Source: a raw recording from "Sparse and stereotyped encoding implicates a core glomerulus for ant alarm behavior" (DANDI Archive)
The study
The authors image calcium in the antennal lobe, the brain's first smell centre, of living clonal raider ants (Ooceraea biroi). They ask how alarm pheromones are represented across its glomeruli and how alike this is between individuals. Ants were given alarm pheromones, general odorants or paraffin oil (negative control).

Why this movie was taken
It is one of many trials, from the general odorant set. A 60-day-old worker received 48% isopropanol from 2.3 to 7.3 s. GCaMP6s is expressed in olfactory sensory neurons (ObirOrco-QF2, 15xQUAS-GCaMP6s); their axons end in the glomeruli, which brighten as calcium rises. Right antennal lobe; up is lateral and right anterior in the raw file, but the picture may be rotated or mirrored. Two-photon, 40 volumes about 1.2 s apart, 0 to 47.18 s; 0.385 µm per pixel. Left: fluorescence, dim planes brightened. Right: rise over the first two volumes, black 0% or less to white +201%; falls are not shown. Both are maximum projections of 8 planes (35-140 µm deep), so depth is lost. Sideways shifts were corrected per plane; depth drift and bleaching were not, and movement can cause speckle, patches or bright edges at right. Not chosen for its content; may be uneventful.

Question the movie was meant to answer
Does fluorescence in the antennal lobe change around the isopropanol stimulus, and if so where, when and for how long?

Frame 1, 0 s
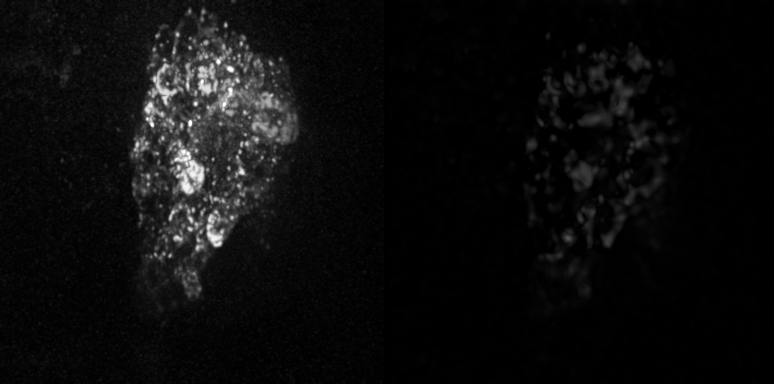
The antennal lobe is at rest here, about two seconds before isopropanol arrives. Olfactory sensory neurons in the antenna detect odorants with receptor complexes that each pair a tuned odorant receptor with the co-receptor Orco. Their axons run to the lobe and, in insects generally, neurons sharing a receptor converge on the same glomerulus, where they synapse with projection neurons and local interneurons. Clonal raider ants have roughly 500 glomeruli, so an odour can be encoded by which ones are active.

Spikes reaching the axon terminals open calcium channels, and GCaMP6s brightens as it binds the calcium, so this movie reports sensory input rather than the lobe's output. The trial asks which glomeruli isopropanol recruits, and for how long.

At baseline, the axons already outline several rounded glomeruli, some with bright rims, probably because terminals concentrate in the outer layer. Bright puncta may be axonal swellings or indicator aggregates. Differences in resting brightness may reflect expression or terminal density as much as calcium. The faint, scattered rises cannot be an odour response; since this volume is half of its own baseline, they probably reflect noise, slight movement or spontaneous activity.

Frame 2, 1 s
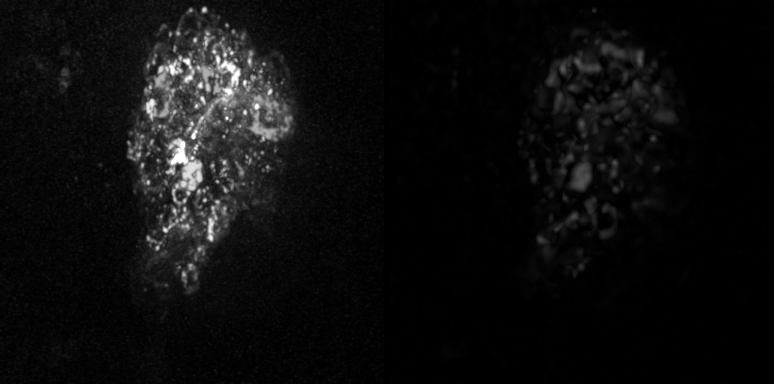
The antennal lobe is still unstimulated, with isopropanol about a second away, so the change here is probably the brain moving rather than sensory neurons firing. In living ants, muscle contraction or haemolymph pulsation can push the brain up and down. Several glomerular rims have faded or changed outline while others appear, and a curved axon bundle has come into view leading toward the bright central glomeruli. Axons cannot grow or rearrange in a second; more likely, the imaging planes now cut the lobe at different depths.

The central glomerulus supports this: it shows a rise in both volumes, although one point in one plane cannot exceed the average of these same two volumes twice. Its signal has probably shifted between planes. Spontaneous firing may add to this but cannot be separated out. The movement is therefore larger than the "slight" I suggested, and it blurs the baseline, so a convincing odour response must be sustained and keep a glomerulus's shape.

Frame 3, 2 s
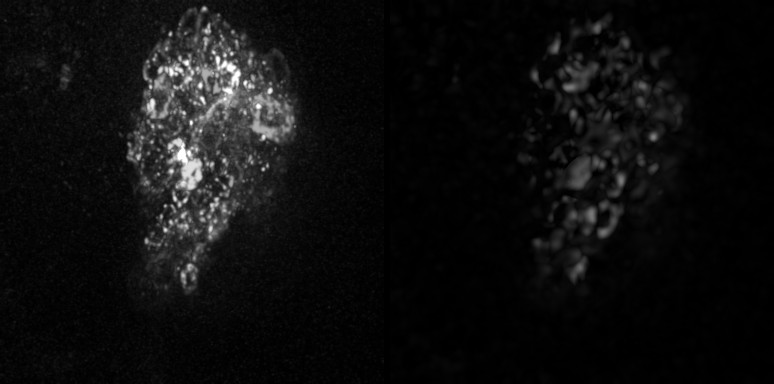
The antennal lobe shows no clear odour response yet, although isopropanol delivery is due to begin at about this moment. Vapour must still reach the antenna and open Orco-containing channels, spikes must travel to the terminals, and GCaMP6s typically needs a few hundred milliseconds to brighten, so sensory neurons could be only beginning to respond.

The brain has paused close to the depth it reached a second ago: the curved axon bundle, the large rimmed glomerulus on one flank and the clumped central glomeruli keep nearly the same outlines. The small rises are somewhat stronger but still patchy, and only partly overlap those at 1 s. This is the first volume outside the baseline, so its differences are no longer damped by being averaged into it, and a baseline that mixes two depths will itself leave apparent rises wherever the two cuts differ. The central glomerulus stays raised, but its rise preceded the odour and cannot by itself mark recruitment. A ring-shaped glomerulus toward the lobe's narrow end has strengthened in roughly the same outline; this could be early calcium entry at its terminals, but a displaced bright rim would look the same.

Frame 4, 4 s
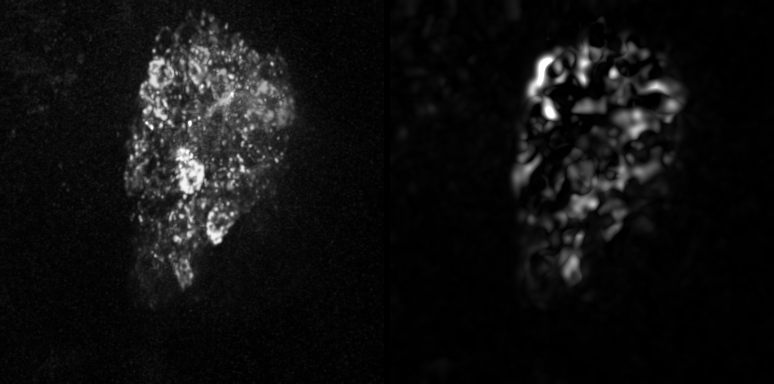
The lobe is now about 1.3 s into isopropanol, so sensory terminals could already be filling with calcium, but movement of the brain looks like the larger effect. The anatomy has just been redrawn more abruptly than at any earlier step, and rises are stronger and more widespread than a second ago. The strongest is a crescent along the outer flank of a ring-shaped glomerulus at the edge of the lobe's broad end, with a compact patch just below it. Calcium entering the terminals of one glomerulus should brighten most of its neuropil, whereas a one-sided crescent fits a bright rim moving into formerly dim space. That ring, visible at 0 s and out of view at 1 and 2 s, is back about 4 µm further outward.

Many puncta have faded, the large rimmed glomerulus on the opposite side has blurred, and the glomerulus on the flank nearer the narrow end is sharp again, as at 0 s, with only a modest rise. The central glomerulus stays bright and has scarcely moved, and its rise is no larger than before, so it shows no sign of recruitment. Some sensory neurons may be responding beneath this motion, and a rise that persists in place would be better evidence.

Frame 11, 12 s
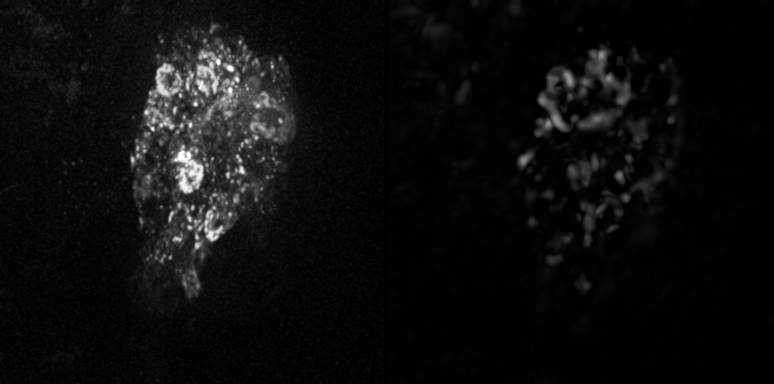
About five seconds after isopropanol ended, the antennal lobe shows no unambiguous lasting response, because the brain has been moving back and forth since 4 s. The strongest rises came at 7 and 8 s, just as the odour stopped, when the ring-shaped glomerulus at the edge of the broad end brightened around most of its rim, close to the top of the scale. Each time, however, the ring sat about 4-5 µm further outward than at 5, 6, 10 and 12 s, and it jumped out again with the strong, widespread rises at 11 s, while the central glomerulus stayed in place. Calcium can brighten a ring but cannot carry it outward and back within a volume. The lobe's total fluorescence meanwhile drifted slightly down, so no broad input is evident.

Now the ring is back inward and shows only a modest rise. That rise, the curved patch beside it and a bar farther inward have recurred since about 5 s through both phases, with the bar and patch weakening. Slow calcium clearance or continued firing of their sensory neurons could explain this, but so could lasting depth drift from a motion-blurred baseline. The central glomerulus keeps its pre-odour weak rise, giving no evidence that isopropanol recruited it.

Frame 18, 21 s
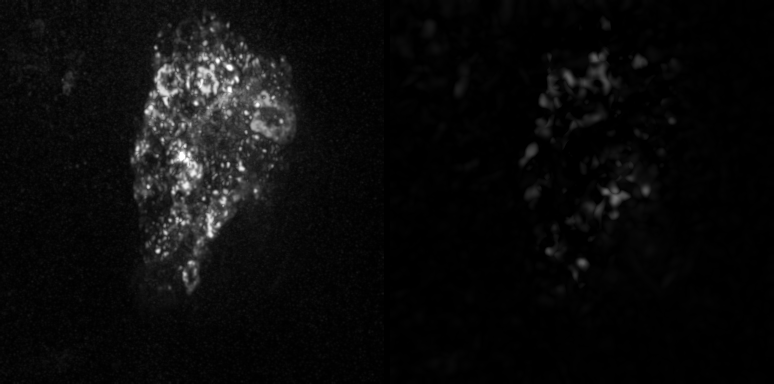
The antennal lobe shows no lasting response about 13 s after isopropanol ended. Since 12 s the rises have nearly vanished at 13 s, flared at 15 and 16 s, faded, flared at 19 s and collapsed again, and each flare found the ring at the broad end displaced outward by about 5 µm. At 15 s even the central glomerulus shifted by some 3 µm and gained a bright crescent on the side it moved toward. The 19 s pattern closely resembles those at 7 and 11 s. Its return so long after the odour, and its collapse across many glomeruli within about a second, fit the brain moving through the imaging planes better than clearance of odour-evoked calcium.

Slow clearance, which I left open at 12 s, now looks unlikely, since the curved patch beside the ring faded at 13 s and came back at 17 s. The ring is still clearly visible, but its rise has shrunk to faint fragments. The tissue has not returned to its starting depth: its outlines match those at 13 s, and the central glomerulus is about a fifth dimmer than before the odour, so its lost rise reflects a different cut. A few patches at the lobe's flank and toward the narrow end remain, probably residual displacement, though local activity cannot be excluded. A brief response during the odour could still be hidden by the motion.

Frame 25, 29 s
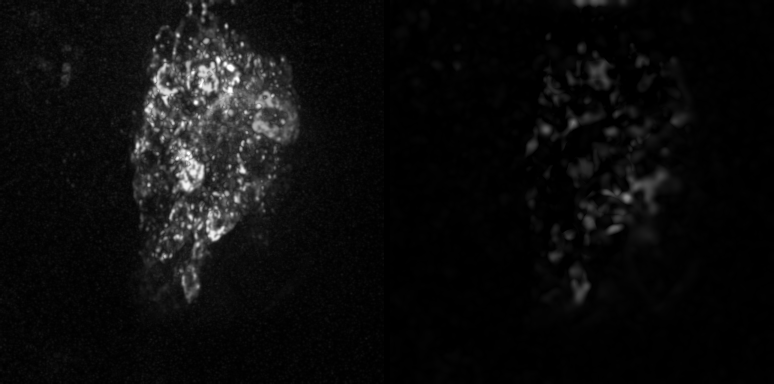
The antennal lobe has come back close to the depth at which the trial began and shows no late odour response, about 22 s after isopropanol ended. This is the quietest stretch so far, and that is informative: rises nearly disappear when the outlines resemble the first volume, as expected if most of them come from displacement. The brain moved between 25 and 28 s and then held nearly still: the central glomerulus regained a fuller, sharper outline, the cup-shaped glomerulus on the flank toward the narrow end reappeared, and beaded fibres, probably sensory axons, run out from the broad end. Calcium could brighten existing terminals but would not change several outlines at once. The motion therefore includes pauses as well as back-and-forth jumps.

The ring-shaped glomerulus nearest the narrow end shows a rise in its own shape at 28 and 29 s, but it has also lengthened and shifted outward, so displacement explains this more simply than firing. A patch on the opposite flank, below the large rimmed glomerulus rather than near the broad-end ring, has brightened too, as it did briefly at 23 s, while the broad-end ring shows little rise. Spontaneous local activity remains possible, but this rise has no clear temporal link to the odour.

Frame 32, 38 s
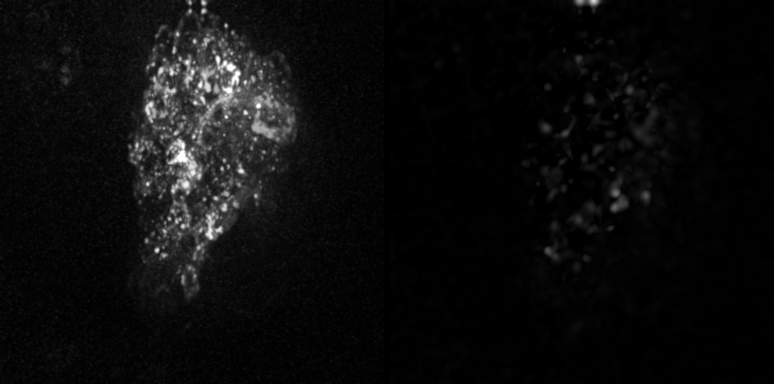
The antennal lobe is still moving through the imaging planes about 30 s after isopropanol ended, and no glomerulus shows a lasting response. The pause seen at 29 s ended at 30 s, when the lobe took on nearly the outlines it had at 1 and 2 s, with moderate rises, the strongest near the cup-shaped glomerulus. At 33 s a bright arc of rises ran along the whole edge of the broad end for a single volume, as the large rimmed glomerulus there was displaced outward. The 30 s outlines returned at 34 and 35 s, those of 29 s at 36 s, and now those of 24 and 25 s. The brain is therefore probably revisiting a few positions. The curved bundle, probably sensory axons, arches toward a central glomerulus that again looks like bright, uneven clumps.

The ring-shaped glomerulus nearest the narrow end remains visible but has lost most of its modest rise of 35 s, and the patch below the large rimmed glomerulus has also faded, leaving scattered spots. Even at 36 s, with anatomy much like that at 29 s, rises were weaker. Bleaching or a small residual depth difference could explain this, as could lower resting calcium, so the fading need not mean that sensory neurons have stopped firing.

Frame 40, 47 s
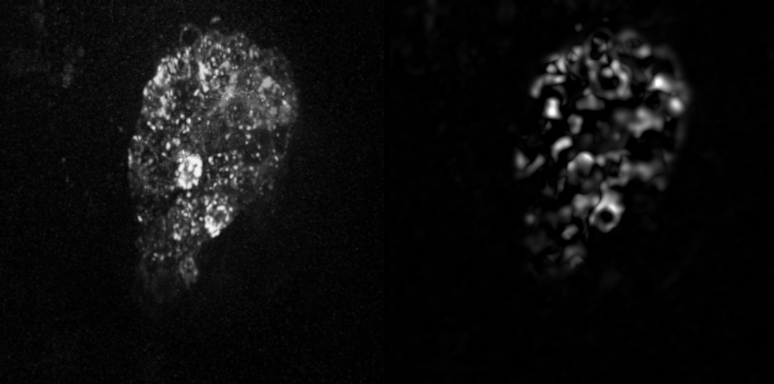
The antennal lobe ends the trial still shifting, with strong, widespread rises 40 s after isopropanol ended that are almost certainly not odour-evoked. From 41 s the curved patch beside the broad-end ring and the bar inward of it brightened again, much as they did between 5 and 12 s, and in similar anatomy. No odour was present, so this weaker pattern, which had been the best candidate for sensory activity, comes back with the position of the tissue.

One rise could still pass for a real response: a rimmed glomerulus on the flank near the narrow end brightens around nearly its whole outline. However, that rise was present at 44 s, largely vanished at 45 and 46 s, and is back now. The central glomerulus rounds up, shifting by about 2 µm, and the curved axon bundle blurs each time it appears. Calcium could pulse in one glomerulus, but would not repeatedly redraw the surrounding anatomy.

This weakens my earlier criterion that a rise keeping a glomerulus's shape favours firing; repeated displacement can produce one too. The compact patch below the broad-end ring also returns, resembling 4 s, so the pattern during the odour needs no sensory input to explain it. The trial therefore shows no isopropanol-locked response, although motion could have hidden a brief or weak one in a few glomeruli.

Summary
Olfactory sensory neurons carry odour signals from the antenna to the glomeruli, where spikes let calcium into their terminals and GCaMP6s brightens. This movie therefore reports sensory input. The resting lobe showed rimmed glomeruli, puncta and one persistently bright central glomerulus. By 1 s, before isopropanol, outlines were already changing, so the brain was probably moving through the imaging planes. The most abrupt change and the first strong rises came at 4 s, during the odour.

Strong rises recurred at about 7-8, 11, 15-16 and 19 s and again at 44 and 47 s. Each time the ring-shaped glomerulus at the broad end sat roughly 3-5 µm further outward than in the weak phases between, while the central glomerulus mostly held still. A different, one-volume arc appeared along the broad end at 33 s. The lobe kept revisiting a few positions: outlines of 0 s came back near 27 and 36 s, when rises almost vanished, and those of 1-2 s at 30-35 and 39 s. Displacement explains most of the changes; calcium may contribute but cannot be separated out.

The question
Partly. Fluorescence changes around the stimulus, but the movie does not show that isopropanol caused it. Rises strengthen at 4 s, 1.3 s into the odour, but together with displaced outlines. The best candidate, a weaker rise in the curved patch and bar beside the broad-end ring from 5 to 12 s, returns at 41-46 s without odour, in similar anatomy. The central glomerulus rose before the odour. Total lobe fluorescence drifted down during the odour, whereas in another isopropanol trial of the same ant, with steadier tissue, it climbed about 10% by 6 s; a response is thus possible in this animal, but not resolved here. In a separate study of this species, 48% isopropanol evoked broad responses in young workers and far weaker ones at two months (PMC11265976), so a small response would not be surprising. A brief, weak or local one could be hidden by motion and the two-volume, motion-blurred baseline.

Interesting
1. The lobe jumps between a few repeating positions, with outer glomeruli moving several micrometres. Muscle contraction or haemolymph pulsation may drive this. High confidence in the movement, low in its cause. Isopropanol could have triggered the jump at 4 s, but similar bursts recur in a paraffin oil trial of another ant, and late in other trials of this ant, so an odour trigger is not needed. Filming the ant's mouthparts and antennae during imaging would test this.

2. Several glomeruli have bright rims and dim cores. In honeybees, most glomeruli receive sensory terminals only in their outer cortex (PMC3807565), and the same layout is likely here. Moderate confidence. Synaptic staining or electron microscopy would show where terminals lie.

3. The central glomerulus stays bright throughout, with an uneven, clumped texture, dimming by about a fifth at some positions. It may receive denser axons, express more indicator or have higher resting calcium. High confidence that it is bright, low in why. Co-expressing a calcium-insensitive fluorophore would separate these, and its presence in other ants would show whether it is a fixed landmark.

